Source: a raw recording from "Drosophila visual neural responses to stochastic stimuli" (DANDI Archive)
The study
The authors image neurons of the motion-detection circuit in the optic lobe of living fruit flies during visual stimulation. They alter ion channel expression in single cell types to ask how the timing of excitatory and inhibitory inputs sets the speed tuning of the direction-selective T4 and T5 cells.

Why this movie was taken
It is one recording of many, not chosen for what it shows, and may be uneventful. The fly is female and, going by its label (Tm3_GC6f_Mi1), a genetic control: Mi1 driver, no manipulation. Related flies carry RNAi against the calcium channel cacophony in Mi1. Tm3 neurons, excitatory medulla inputs to T4, express GCaMP6f (brighter when calcium rises; 930 nm excitation). One grey fluorescence panel, 0 to 59.69 s, 195 frames, each averaging 4 raw frames (about 0.31 s at the stated 13 Hz; the series header says 3 Hz, taken to be an error). It is an excerpt (raw frames 6879-7658 of 11577), apparently already motion-corrected, so black margins and jumps are possible; 1 px smoothing, fixed contrast, no bleaching correction. The stimulus during this clip is not stored; stripes or uniform flicker are probably stray stimulus light. Scale is not recorded; the picture may be rotated or mirrored.

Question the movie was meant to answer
How does calcium in Tm3 neurons vary over time during a visual stimulation session in this control fly, and where in the field?

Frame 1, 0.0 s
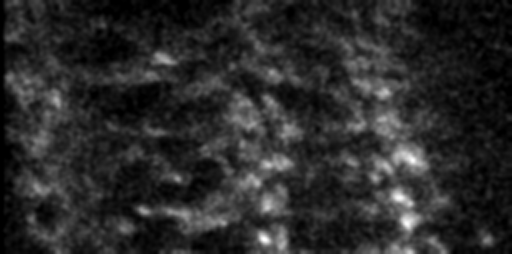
Tm3 neurons carry brightness information from the outer medulla toward the motion detectors. From other work, each runs through the medulla depth but is multicolumnar, with wide collaterals in layers M1 and M5 and processes in M10 that cannot be assigned to single columns (PMC5435463). It receives L1 lamina input, downstream of the photoreceptors, and its axon continues to the lobula. Tm3 depolarizes when light brightens, calcium enters through voltage-gated channels, and release in layer M10 excites T4 alongside Mi1. T4 compares such excitation with differently timed inputs, including inhibition, to compute direction. Here GCaMP6f reports Tm3 calcium while Mi1 keeps its normal cacophony, giving the reference against which the knockdown is judged.

The Tm3 processes form three patchy bands, with the brightest swellings in the band opposite the faint edge band, and thin neurites running between bands. This fits layered arbors or terminals joined by axons that run across the layers. The middle band, lying between two others, is probably the M5 collaterals; which outer band includes M10 cannot be told from this frame. The dark round gaps are probably unlabelled cells, neuropil or trachea. Calcium-dependent signal is uneven among swellings, but one frame cannot separate activity from differences in expression, membrane density or focus. I therefore take this as a starting level, possibly already mid-stimulus, to compare with later frames.

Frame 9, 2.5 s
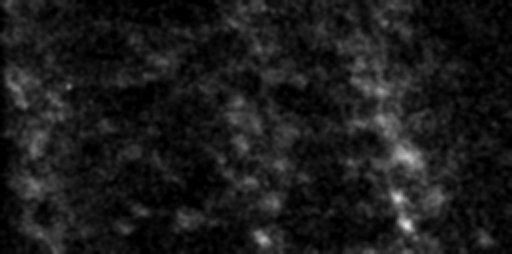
Tm3 calcium probably had a brief high at 1.2 s, when swellings in the middle band and the brightest band, with neurites between them and to a lesser degree the edge band, brightened together within one 0.3 s frame and were dimmer again by 1.5 s. Signal then stayed near its earlier level until the last few frames of the interval. By 2.5 s the middle-band swellings and long neurites have faded well below their starting level, while a few swellings in the brightest band keep much of their signal.

A rise shared across layers would fit depolarization spreading along whole cells, and the fast return would fit calcium being pumped out and buffered once light-driven input weakens; GCaMP6f can follow changes this fast. The dimming at 2.5 s is less specific: it comes mostly within one frame, and the edge band and the dark surround lose signal as well, so a change of focus or of background light probably contributes. With the stimulus unknown and only one dim frame, I cannot call this a lasting fall or a light response. The persistent swellings may simply hold more indicator, or have higher resting calcium.

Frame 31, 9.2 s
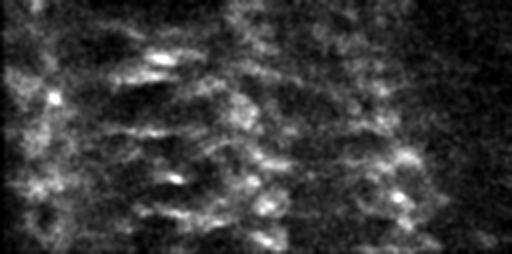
Tm3 neurons probably underwent a strong calcium rise by 9.2 s, after several seconds in which the middle band stayed near its low level. The middle-band swellings and the columnar neurites running toward the edge band brighten most, nearly doubling within the last frame, while the edge band as a whole gains less, although one compact spot there brightens strongly. The persistent swellings in the formerly brightest band gain only modestly and the dark surround hardly changes, so a field-wide increase in excitation or stray light would not explain the pattern.

Two earlier changes are different. From 5.8 to 7.1 s neurites become crisp in several layers while the middle band stays dim, which suggests tissue moving into focus. From 7.4 to 8.0 s the edge band brightens, with the surround rising too, and then falls back at 8.3 s, without a matching middle-band rise. At 9.2 s the same neurites are both brighter and broader, as expected if depolarization opened voltage-gated channels along the cells, perhaps after a brightening stimulus. The weak gain in persistent swellings might reflect high resting calcium or a different local response. A tilt of the focal plane could still contribute, and the stimulus is unknown.

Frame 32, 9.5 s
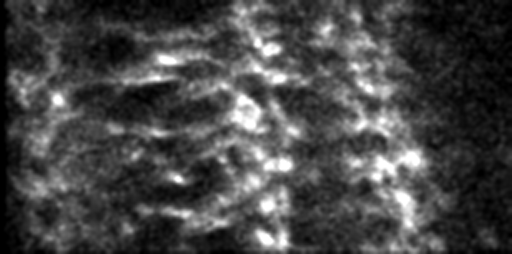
Tm3 calcium probably rose further, now mainly in the middle band and the band opposite the edge band. Within one frame many swellings in both bands brighten strongly, while the columnar neurites toward the edge band barely gain and the edge band stays the same or dims slightly. That weakens my suggestion at 9.2 s that high resting calcium held the opposite band back, since that band can clearly brighten.

Depolarization should cross a Tm3 column within milliseconds, so a 0.3 s lag between layers is unlikely to be conduction. Local differences in calcium entry, buffering or clearance could favour the swellings, which are probably arbors or terminals with dense calcium channels. However, swellings and an oblique process that were barely resolved now look crisp, and the tissue has shifted slightly, so movement into focus probably contributes. A light-driven response remains plausible, but unproven without the stimulus record.

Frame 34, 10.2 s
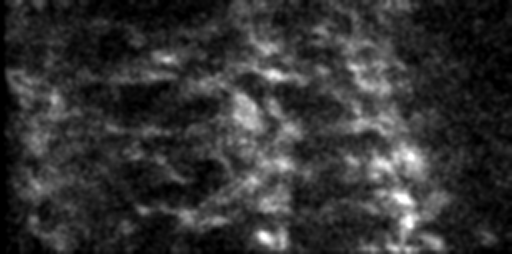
Tm3 calcium probably began to fall after about a second near its high. The middle band and the band opposite the edge band stay bright through 9.8 s, although columnar neurites and edge-band swellings have already dimmed; by 10.2 s the middle band and the neurites have dropped sharply within one frame, with the middle band still about halfway between its peak and its earlier low level. Closing of voltage-gated channels as drive weakens, with pumps and buffers clearing calcium, could do this, and GCaMP6f decays fast enough in other neurons to follow it.

Several swellings in the opposite band keep much of their signal, as they did at 2.5 s. That repeat could mean slower clearance, higher resting calcium or more indicator there, but also the same tilt of the focal plane. The large middle-band swelling loses its dim centre and nearby arched neurites nearly vanish, so movement through focus probably contributes. The rise and fall resemble a brief response, but without the stimulus record I cannot tie them to light.

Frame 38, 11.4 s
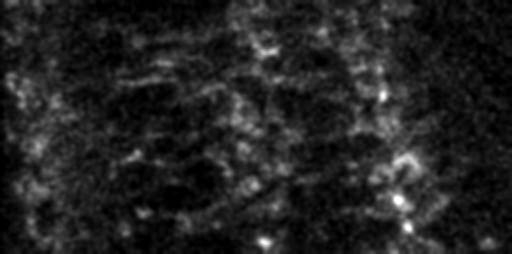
Tm3 calcium probably kept falling towards its earlier low level, mostly by 10.8 s and more slowly after that. The tissue flips between two focal states: at 10.5 and 11.4 s neurites are crisp and a bright patch in the band opposite the edge band opens into a ring around a dark core, probably terminals around an unlabelled profile, while at 10.2, 10.8 and 11.1 s it looks filled. Comparing similar states, the middle band is dimmer at 10.8 than at 10.2 s, and at 11.4 than at 10.5 s, so focus alone is a less likely cause of the fall. A fast drop with a slower tail would fit calcium clearance and unbinding from GCaMP6f.

The edge band changes little, and a few swellings in the opposite band, plus one at the margin of the middle band, stay bright. Their persistence in both focal states favours more indicator or higher resting calcium over tilt. The small spot that flashes in the opposite band only in crisp frames is probably focus, not activity.

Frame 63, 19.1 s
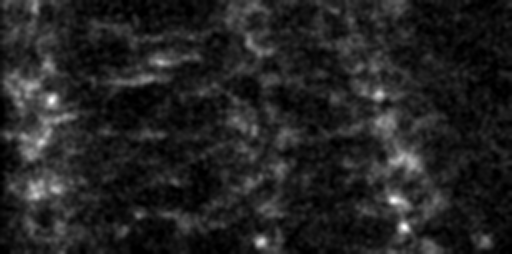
Tm3 neurons probably had a second, weaker calcium rise at 13.8 to 14.2 s, strongest at 14.2 s, and were back near their low level by about 15 s. Swellings in the opposite band gain most, with the middle band, and the edge band less so, rising with them. Both bright frames outshine equally blurred frames before and after, so focus alone explains this poorly. The strong gain in the opposite band, as at 9.5 s, is consistent with shared depolarization and strong calcium entry at arbors or terminals. Whether light drove it remains unknown.

Two abrupt changes follow that look different. At 15.7 s the edge band jumps within one frame to its brightest level so far, the columnar neurites nearly double and the middle band rises by more than half, while many thin processes turn crisp; all fade by 16.6 s. At 17.5 s the edge band, with one compact spot, and the adjoining neurites brighten again within one frame, the middle band less, and the edge band then stays raised through 19.1 s. Newly resolved processes suggest the plane moved onto other parts of the Tm3 arbors each time, and the dark surround also rises, so calcium entry is possible but not needed. The persistent swellings in the opposite band survive the dim phases, favouring high indicator or resting calcium.

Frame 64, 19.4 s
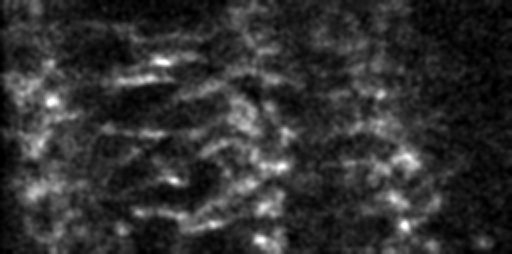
Tm3 neurons probably began another calcium rise within this single frame, centred on the middle band and the columnar neurites. The large middle-band swelling doubles, the oblique and arched processes around it and swellings along the band margin brighten strongly, and the neurites toward the edge band gain by about three-quarters. The edge band gains little overall, and the opposite band rises by about a quarter, with its persistent swellings gaining modestly. The dark surround barely changes. This resembles the onset at 9.2 s, before the opposite band joined in, so the repeated pattern modestly favours shared drive to these neurons, with calcium entering through voltage-gated channels, over a general rise in light.

Focus is a serious rival: the arched and oblique processes, barely resolved at 19.1 s, become crisp while parts of the edge band lose sharpness, as a tilting plane would produce. The same arbor geometry could also make a repeated movement look like a repeated response. Whether the opposite band brightens next will help test this, but the unknown stimulus leaves the cause open.

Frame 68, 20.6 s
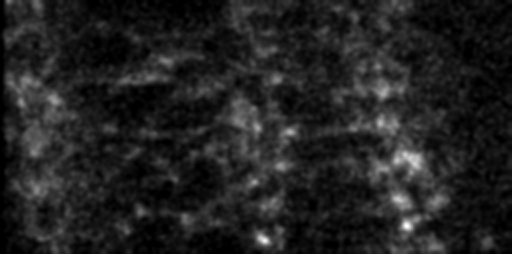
Tm3 calcium in the middle band probably peaked at about 19.7 s and then fell over roughly a second. At the peak, the large swelling brightens into a ring and swellings along the band margin brighten with it. By 20.0 s the ring and arched processes are dimmer but still well resolved, and they dim again by 20.3 s, so focus alone explains this early fall poorly. Calcium extrusion and buffering after channels close would fit.

By 20.6 s the arched processes and columnar neurites have faded to near their pre-rise level, while a thin neurite between the middle and opposite bands becomes clearer, so a plane shift probably adds to the last step. The opposite band joins only weakly: it gains about a third by the peak, then holds as the middle band fades. That weakens my comparison with 9.2 to 9.5 s and leaves either calcium entry mostly in one layer or a tilt favouring the opposite band. The persistent middle-margin spot brightens and dims with its band, so it too probably follows calcium, although it never becomes dark.

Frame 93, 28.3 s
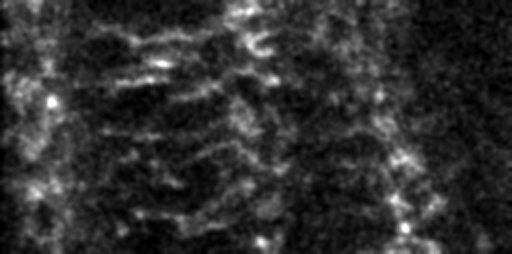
Tm3 neurons probably kept calcium low in the middle band and columnar neurites for most of this interval, apart from a small rise at 21.5 s, then had another rise at 28.3 s. During the fall, the large middle-band swelling is still resolved as a ring at 23.1 s yet is dimmer than at 21.8 s, so calcium clearance probably contributes. By 24.6 s it is diffuse, and focus may deepen the low phase. At 26.2 s the neurites toward the edge band brighten and sharpen for a single frame, more likely refocusing than a response.

The edge band brightens first, from 27.4 s, and its compact spot seen at 17.8 s returns then. At 28.3 s the neurites between the edge and middle bands and the curved processes of the middle band brighten strongly within one frame, and the large swelling gains by about half. The opposite band gains little beyond the rise in the dark surround, which is at its highest of the movie so far. Depolarization opening calcium channels could do this, but the processes also sharpen. A plane shift and extra background light or out-of-focus signal therefore probably account for a large part, and the stimulus link stays unknown.

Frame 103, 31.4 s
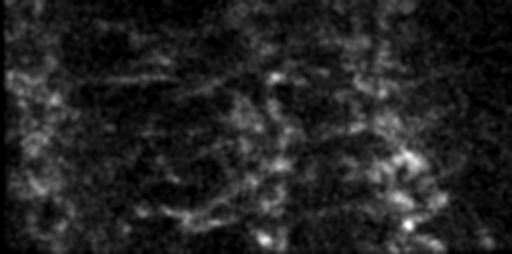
Tm3 calcium probably fell quickly from the 28.3 s high, then partly rebounded, while slower tissue movement changed which processes were in the plane. The columnar neurites and curved middle-band processes dim by 28.9 s and fade to near their low level at 29.2 s. The edge band and the dark surround drop in that same frame, so a loss of background light or out-of-focus signal is part of this step. The bright neurites lose several times more than the surround, however, while the persistent spots hold, so it is not the whole cause. Calcium clearance after channels close could contribute, but so could lost focus.

At 29.8 s the neurites, arched process and large middle-band swelling brighten again, perhaps with renewed calcium entry, and the surround hardly changes. The curled process that was bright at 28.3 s does not return with them, which favours a changed plane. By 31.4 s the neurites toward the edge band fade again, while swellings on the middle band's other margin and neurites toward the opposite band become clearer. There, the bright patch opens into a ring, as in the crisp state at 10.5 and 11.4 s. This last redistribution is therefore probably mostly focus, not calcium moving between layers.

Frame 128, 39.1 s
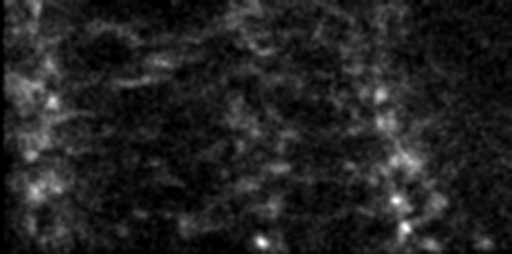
Tm3 neurons probably had another calcium rise that peaked at 32.0 s, mainly in the middle band. Within one frame the large swelling and arched process brighten by more than half, the oblique process and middle-margin spot gain less, and the opposite band gains modestly, while the neurites toward the edge band hardly follow. The swelling is already dimmer at 32.3 s and back to its earlier level by 32.6 s, which fits channels closing and calcium being cleared. A weaker rise at 33.8 s affects the large swelling and one arched process below it, and by 35.1 s the middle band is low. Part of the swelling still resolves as a small ring then but is much dimmer, so clearance probably contributes, although the arched process disappears and lost focus may add.

A different brightening comes at 38.2 s. The neurites toward the edge band double, the arched process and the branched arbor at the end of the middle band brighten, and the edge band, swelling and dark surround rise too. Most of this fades by 38.8 s, but the edge band stays raised through 39.1 s, where some processes curve round an unlabelled profile. Crisp new processes suggest a plane shift like those at 15.7 and 17.5 s, although calcium entry could add to it. The middle-margin spot never falls below its usual floor, arguing against severe bleaching.

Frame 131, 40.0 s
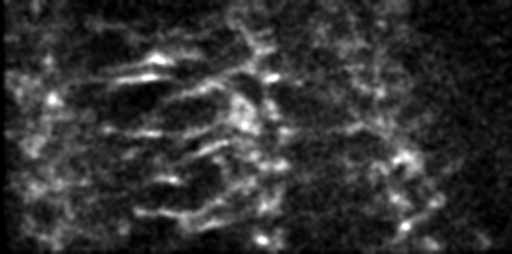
Tm3 neurons probably had another fast calcium rise, from a low at 39.4 s to a strong high at 40.0 s, along the columnar neurites and in the middle band. At 39.7 s the neurites and arched processes emerge faintly, which could be refocusing or early calcium entry. One frame later the same processes, in nearly the same places, are much brighter, and the large swelling, already dimly resolved, doubles. Calcium entry through channels opened by depolarization explains this last step better than focus alone.

A thin neurite linking the middle and opposite bands also appears, and much of the opposite band gains by about a third to a half, consistent with excitation along whole cells. The edge band holds, apart from its compact spot, and the dark surround ends close to where it began, so a field-wide flash of stray light is unlikely, although a tilt could still contribute. The strong middle-band highs at 9.5, 19.7 and 40.0 s fall about ten or twenty seconds apart, perhaps reflecting a repeated stimulus, but the highs at 28.3 and 32.0 s do not fall at that spacing and the stimulus is unknown.

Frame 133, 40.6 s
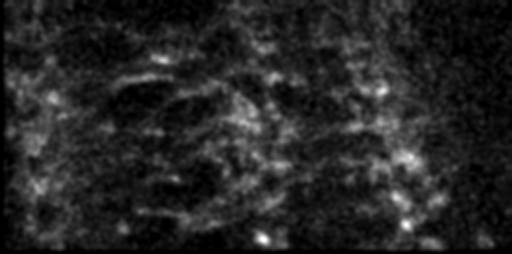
Tm3 calcium probably fell over about 0.6 s after the 40.0 s high, in the columnar neurites first and the large middle-band swelling later. By 40.3 s the neurites toward the edge band and the arched process have dimmed, while the swelling is still about as bright; by 40.6 s it has dropped too. The same order appeared around 10 s. Thin processes have more membrane per volume, so pumps could clear their calcium sooner, although a change of focus between frames could also produce this order.

One neurite toward the edge band and the arched process remain traceable at 40.6 s yet are much dimmer, which favours clearance after channels close. The oblique process beneath the swelling is lost, however, while some opposite-band swellings brighten and thin neurites leading to them become clearer. As at 20.6 s, this suggests a tilt adds to the last step. The persistent middle-margin spot again holds, arguing against a general loss of signal.

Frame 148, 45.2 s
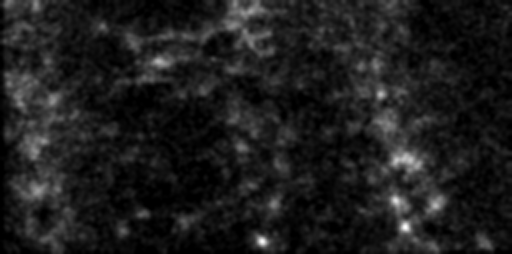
Tm3 calcium in the middle band probably stayed at an intermediate level until about 41.2 s, then declined unevenly to a low by 44.3 s, so the drop at 40.6 s was only the first step. The large swelling and arched process dim by 41.8 s but brighten again at 42.2 s and, with the neurites and the other bands, at 43.4 s, each time for about one frame. Repeated weak calcium entry followed by clearance could produce this, but such brief changes could also come from the tissue moving in and out of focus. The opposite band and middle-margin spot remain comparatively bright.

At 44.9 s one neurite and a branched arbor at the end of the middle band brighten, and at 45.2 s they still stand out although they are already dimming, while the rest of that band is low. The compact swelling beside them also gains, which hints at local calcium entry. From other work, Tm3 cells are multicolumnar, with wide collaterals (PMC5435463), so such a patch need not be one column, although one cell or group could be driven alone. The same arbor stood out at 15.7, 28.3 and 38.2 s, so a plane that keeps returning to it is equally plausible.

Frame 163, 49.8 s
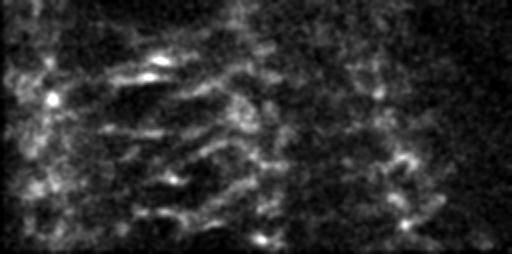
Tm3 neurons probably kept calcium low in the middle band until 49.5 s, then had a strong rise by 49.8 s in the columnar neurites and middle band. The arched process and large swelling, faint at 49.2 s, roughly double in brightness in nearly the same places, favouring calcium entry through channels opened by depolarization. The opposite band gains modestly and the dark surround little, so this is not a field-wide flash, although a tilt may still contribute.

An earlier change at 48.0 s looks different: the edge band and its compact spot brighten abruptly, with sharper neurites and only a brief, smaller middle-band gain, and the edge band stays raised until the main rise. The surround rises then too, so focus or background light is a likely cause. The branched arbor seen at 45.2 s had faded by 47.4 s and recovers only partly now, so it may lie in a different plane.

Strong middle-band highs now fall near 9.5, 19.7, 40.0 and 49.8 s, close to ten seconds apart or a multiple of it, with only a weaker peak at 29.8 s. The edge band brightened one to two seconds before several of them. This makes a repeating visual stimulus more plausible, although highs at 14.2, 28.3, 32.0 and 38.2 s fall between, and periodic or stimulus-evoked movement remains possible.

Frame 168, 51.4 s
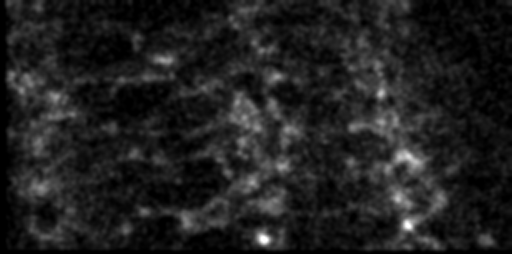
Tm3 neurons probably kept calcium high in the middle band for about a second after the columnar neurites began to decline, then lost much of it within one frame. The neurites toward the edge band fade stepwise from 50.2 s and are weak by 50.8 s, while the large swelling and the band's far margin brighten to about 50.5 s and are still bright at 51.1 s. By 51.4 s the swelling keeps its outline and mottled texture but is much dimmer, which favours calcium extrusion and buffering after channels close over simple loss of focus.

This neurite-first order repeats that near 10 and 40 s, consistent with faster clearance in thin processes or longer calcium entry at arbors or terminals. However, the tissue shifts slightly sideways from 50.2 s, one frame after the brightening began, the compact edge-band spot fades early and parts of the opposite band become brighter and clearer, so a recurring tilt could contribute to the same order. The movement followed the rise rather than preceding it, which leaves calcium as the likelier cause of the onset. At 51.4 s every band and the dark surround dim together by about a fifth, so part of that last step is field-wide; the middle-band swelling loses more, over a third.

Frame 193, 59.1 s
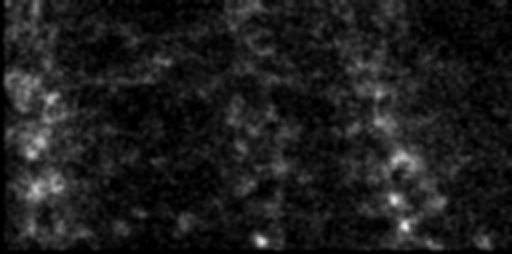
Tm3 neurons probably returned to low calcium in the middle band by about 53 s, then made only a small recovery that peaked near 57.5 s. The large swelling is still outlined at 52.6 s but has broken into faint patches by 53.8 s, so lost focus probably adds to calcium clearance. From 57.2 to 57.5 s the neurites toward the edge band sharpen and the middle and opposite bands gain slightly along with the dark surround; all have faded by 59.1 s. This is too weak to count as a clear response.

Edge-band swellings behave differently, brightening gradually from about 55 s to 57.5 s and keeping only part of the gain at 59.1 s. One gains a second lobe and a process curves round an unlabelled profile, so new parts of the arbor probably drifted into the plane, although local calcium entry could add to this. Similar edge-band gains came near 7.5, 17.5, 27.5, 38.2 and 48.0 s, about one to two seconds before most of the strong highs, suggesting recurring movement or background light, perhaps linked to the stimulus. No new high has begun by 59.1 s, so the ten-second spacing remains untested here.

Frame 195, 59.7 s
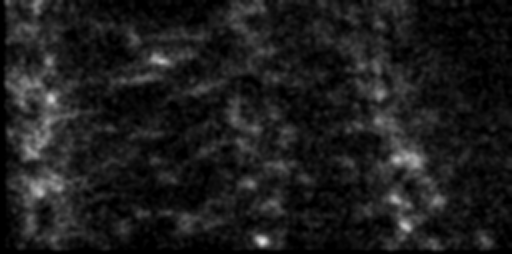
Tm3 neurons show no clear new calcium high by the end of the clip. Between 59.1 and 59.7 s several columnar neurites between the edge and middle bands become sharp and modestly brighter, and a swelling among them brightens in both steps. The middle band itself stays dim, while edge-band swellings hold or dim slightly. Several thin processes are newly resolved, so movement into focus probably explains most of this, as at 48.3 s. Early calcium entry is also possible, since neurites emerged faintly at 39.7 s, one frame before the 40.0 s high. A ten-second rhythm would place the next high at about now, so the recording stops too soon to test it.

Across the clip, Tm3 calcium probably rose repeatedly for about one to two seconds, mainly in the middle band and its neurites. The persistent middle-margin spot is still bright, arguing against severe bleaching. Without the stimulus record, and with recurring movement, a visual response remains plausible but unproven.

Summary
Tm3 neurons run through the depth of the medulla. From other work, they collect L1 input over more than one column, with wide collaterals in M1 and M5 (PMC5435463); they depolarize when light brightens, calcium enters through voltage-gated channels, and transmitter release excites T4, which compares this input with differently timed ones to compute direction. GCaMP6f reports the calcium step.

In this control fly, Tm3 calcium probably rose repeatedly for about one to two seconds, mainly in the middle band, probably the M5 collaterals, and the columnar neurites. The clearest highs came near 9.5, 19.7, 40.0 and 50 s, with others near 14.2, 28.3, 29.8 and 32.0 s. Brief brightenings at 15.7 and 38.2 s came with sharper processes and a brighter surround, and look more like focus. Swellings often stayed traceable while dimming, which favours calcium clearance after channels close over focus alone. The opposite band joined strongly at 9.5 and 14.2 s and more weakly at other highs. The edge band followed its own course, brightening about one to two seconds before most of the strong middle-band highs, probably partly through tissue drift or background light. A middle-margin spot kept the same floor from start to end, so severe bleaching is unlikely. Movement through focus probably contributed to most changes.

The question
The movie answers this partly. Tm3 signal varied most in the middle band and in the neurites between it and the edge band. It was low for seconds, then rose within one to a few frames and fell over about one to two seconds. The best evidence is 39.4 to 40.6 s and 49.5 to 51.4 s, where the same processes brightened and dimmed in nearly the same places, and at 49.8 s a sideways shift of the tissue began only after the brightening. The 28.3 s high is less secure, because processes also sharpened and the dark surround rose. The movie cannot show that light caused the rises, since the stimulus is not stored, nor separate calcium fully from focus. It also cannot identify the layers with certainty or show any effect of cacophony knockdown.

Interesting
First, the middle-band signal repeats about every 10.2 s, with strong highs near 9.5, 19.7, 40.0 and 50 s but only scattered ones near 30 s. Two control flies of the same study without the Mi1 driver show the same ten-second cycle clearly; in one, the bands and neurites brighten by 40 to 100 per cent while the cell bodies gain only about a fifth, which favours calcium over movement. A repeated stimulus is therefore the likeliest cause here too. Confidence is moderate: other highs fall between, and the edge band and surround may follow periodic movement or stray light. Aligning the full recording to stimulus times, with a calcium-insensitive red marker in Tm3, would settle it.

Second, columnar neurites dimmed before middle-band swellings near 10, 40 and 50 s. Thin processes may clear calcium faster, or calcium entry may last longer at arbors or terminals. Confidence is low, because the tissue also shifted during at least two of these episodes and a recurring tilt could give the same order. Fast volumetric imaging with that marker, and local manipulation of calcium channels or pumps, could test it.

Third, a middle-margin spot and several opposite-band swellings stayed bright through low phases, yet still brightened at the strongest highs. Local indicator enrichment or high resting calcium could explain the high floor. I am fairly sure of the persistence, not its cause. Fluorescence-lifetime imaging with a suitable calcium sensor, or a ratiometric indicator, could distinguish them.

